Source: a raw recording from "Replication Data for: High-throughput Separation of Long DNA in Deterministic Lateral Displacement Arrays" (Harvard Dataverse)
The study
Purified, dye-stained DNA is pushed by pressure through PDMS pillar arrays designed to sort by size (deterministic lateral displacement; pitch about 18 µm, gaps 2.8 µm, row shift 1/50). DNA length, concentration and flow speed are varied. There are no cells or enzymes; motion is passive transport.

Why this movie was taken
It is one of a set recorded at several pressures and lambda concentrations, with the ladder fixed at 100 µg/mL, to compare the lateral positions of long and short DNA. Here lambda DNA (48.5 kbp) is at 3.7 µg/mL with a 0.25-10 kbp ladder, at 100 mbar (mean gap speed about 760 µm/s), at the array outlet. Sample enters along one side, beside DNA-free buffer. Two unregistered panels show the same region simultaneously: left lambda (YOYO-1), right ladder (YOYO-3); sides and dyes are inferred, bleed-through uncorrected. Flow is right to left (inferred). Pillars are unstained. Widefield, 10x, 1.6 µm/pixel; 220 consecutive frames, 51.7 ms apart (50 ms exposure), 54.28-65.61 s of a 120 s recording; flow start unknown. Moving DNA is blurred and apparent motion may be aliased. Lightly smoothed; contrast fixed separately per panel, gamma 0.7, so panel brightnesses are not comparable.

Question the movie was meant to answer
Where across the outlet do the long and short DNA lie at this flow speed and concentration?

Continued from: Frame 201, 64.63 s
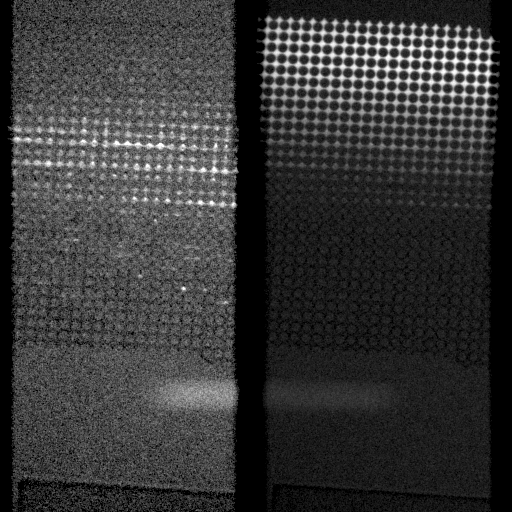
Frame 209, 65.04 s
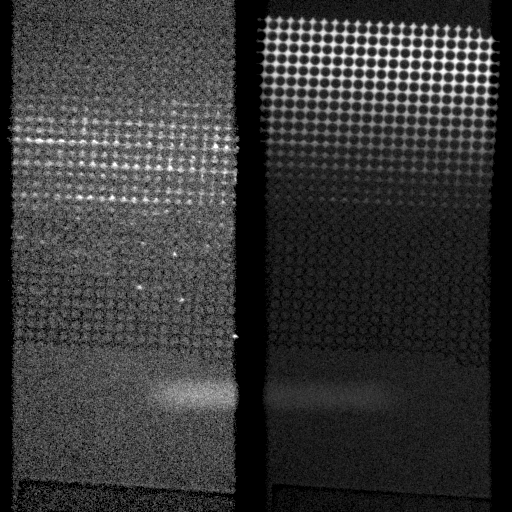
Lambda's pulses keep moving down their own rows as the dense band is replenished. The elongated sample-side load advances at about 350-400 µm/s to near the downstream edge, while fresh DNA enters that row upstream by 64.99 s. The outer-flank load travels at roughly 250-350 µm/s, with weaker DNA behind it, and its faint ladder-panel counterpart shifts downstream too, as bleed-through would.

A cross-flow streak recurs in one upstream inter-pillar column throughout this interval, and the rows it joins change because the DNA in it moves sideways. Signal there leaves the buffer-side dense row and drifts toward the sample side, covering about a row in roughly 0.4 s. This is the direction of zigzag steps, and it indicates that some lambda leaves the dense row, although single molecules cannot be followed within it.

Two bright outliers in adjacent rows keep their rows and spacing at about 170 µm/s. Both fade together at 64.83 s and then reappear compact, consistent with fast gap transit between slow spaces. Another enters beside the array's buffer edge. The main ladder profile is unchanged, so separation remains partial.

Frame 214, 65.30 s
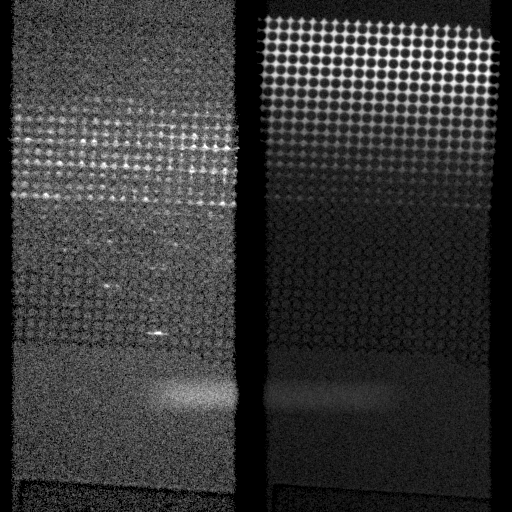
Lambda's pulses drain and reload row by row. The outer-flank load moves downstream at roughly 350 µm/s and breaks into clusters, while a new load enters behind a weaker stretch. The sample-side dense row empties downstream, yet its fresh supply advances at only about 150 µm/s. Dwelling at pillars could slow it, although a faint leading edge would be missed.

The object near the array's buffer edge travels at about 500 µm/s, or 1.5 pillars per frame, alternating between one bright spot with streaks and paired spots. That pattern fits lingering in slow spaces and crossing gaps quickly. The two 170 µm/s outliers keep their rows, but by 65.30 s one is paired while the other is faint; their earlier joint fading therefore reflected shared exposure timing, not coupled motion. Nearer the band, another object holds beside one pillar column until about 65.25 s and slips partway toward the next sample-side row before fading, again like the start of a zigzag step, while a faint streak nearby passes at about 600 µm/s.

The main ladder profile is unchanged; separation remains partial.

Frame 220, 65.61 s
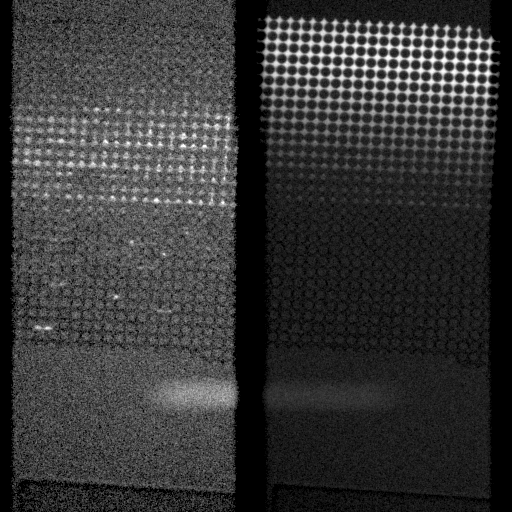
Lambda keeps reloading along its rows as the recording segment ends. The slow front in the sample-side dense row speeds up to roughly 250-300 µm/s. Fresh outer-flank DNA moves at about 250 µm/s while older clusters there drain. Just buffer-side of the other dense row, an upstream spot recurs beside one pillar column for about 0.2 s. Brief holding is likely, as at the start of the slow sideways slips seen elsewhere, though successive molecules could mimic it.

Among the outliers, the edge object speeds up to about 590 µm/s. The former 170 µm/s pair diverges to roughly 260 and 190 µm/s, confirming independent motion. None of these visibly changes row.

The main ladder profile is unchanged. Across this segment, ladder DNA stays beside the sample-side wall and lambda stays displaced over its fading flank, so size separation persists but is partial. The slow steps of some lambda back toward the sample side are one probable reason.

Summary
Pressure-driven flow carries stained DNA through a tilted pillar array, with no active biology. DNA that behaves as small zigzags with the stream, while DNA that behaves as large is bumped sideways. Sorting was already established at 54.28 s and its layout held to 65.61 s. Ladder DNA stayed beside the sample-side wall, fading over about a dozen rows, and lambda stayed in a band roughly ten rows wide over that fading flank and slightly beyond.

The lambda supply kept changing. Pulses moved along individual rows, mostly at 200-450 µm/s: a dense pulse arrived by 57.23 s, reached the downstream edge by 58.06 s and had largely drained by 59.40 s. Two rows dominated from 62.51 to 64.01 s, and the outer flank reloaded by 65.61 s. Rare bright objects crossed far into the buffer at about 150-650 µm/s, mostly without changing row.

Some lambda did change row. Objects just beyond the band repeatedly stopped between successive pillars and slipped toward the sample side at about 10-40 µm/s. Two clear cases then continued in the next row, by 57.23 and 61.37 s. Of 24 objects held beside one column for at least four detected frames, 19 slipped this way and none clearly slipped the other. Lambda signal in the band showed the same directed drift, mainly in the upstream half of the view. Lambda therefore mixes bumping with occasional zigzag steps.

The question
Mostly answered for this condition. Ladder DNA peaks near row 4 from the sample-side wall, falls to half by about row 9, to about an eighth by row 14 and to near background by rows 16-17. Most lambda lies at about rows 9-18 of nearly 30, brightest at rows 12-14, and isolated objects extend almost to the array's buffer edge. Long DNA is therefore displaced by about eight to ten rows at 100 mbar and 3.7 µg/mL, but it overlaps the ladder's flank. The profile is the same at the start and end of the segment.

Row counts are approximate because the panels are unregistered. Ladder-panel fluctuations in the lambda rows follow the lambda panel at the same row and instant, as bleed-through would, although dye exchange remains possible. Bleed-through and independent contrast prevent measuring purity. One condition cannot reveal pressure or concentration effects.

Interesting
1. Lambda steps back toward the sample side, in the slow spaces between successive pillars (57.23 and 61.37 s are clearest). Each step costs one row of displacement, so this could explain why lambda forms a middle band instead of reaching the buffer edge. A lateral flow set by the array's geometry and boundaries, or stretching that makes a coil act smaller, could drive it; why the steps concentrate in the upstream half of the view is unknown. The steps and their direction are certain, their frequency per molecule is not. Use sparse lambda, millisecond exposures and views along the whole array, with tracer beads below the critical size to map lateral flow.

2. Bright objects travel far beyond the main band (57.23, 59.97, 65.61 s), and some change speed within one track. They could be aggregates, concatemers or compact coils displaced more fully than sheared lambda. Their presence is certain, their identity is not. Heat lambda to melt its sticky ends, cool it rapidly, compare outlier counts and image single molecules at higher magnification.

3. Lambda arrives in pulses, sometimes shared by neighbouring rows, and cross-flow streaks join lambda-rich rows, one spanning about 60 µm at 59.40 s. Upstream clumping or uneven loading could cause the pulses, and several molecules stepping together could make the streaks. Collective waves are less likely, because they were reported in lambda near 400 µg/mL, about four times its overlap concentration (PMC10893274). Image inlet and outlet, cross-correlate rows, and repeat with diluted lambda and without ladder.

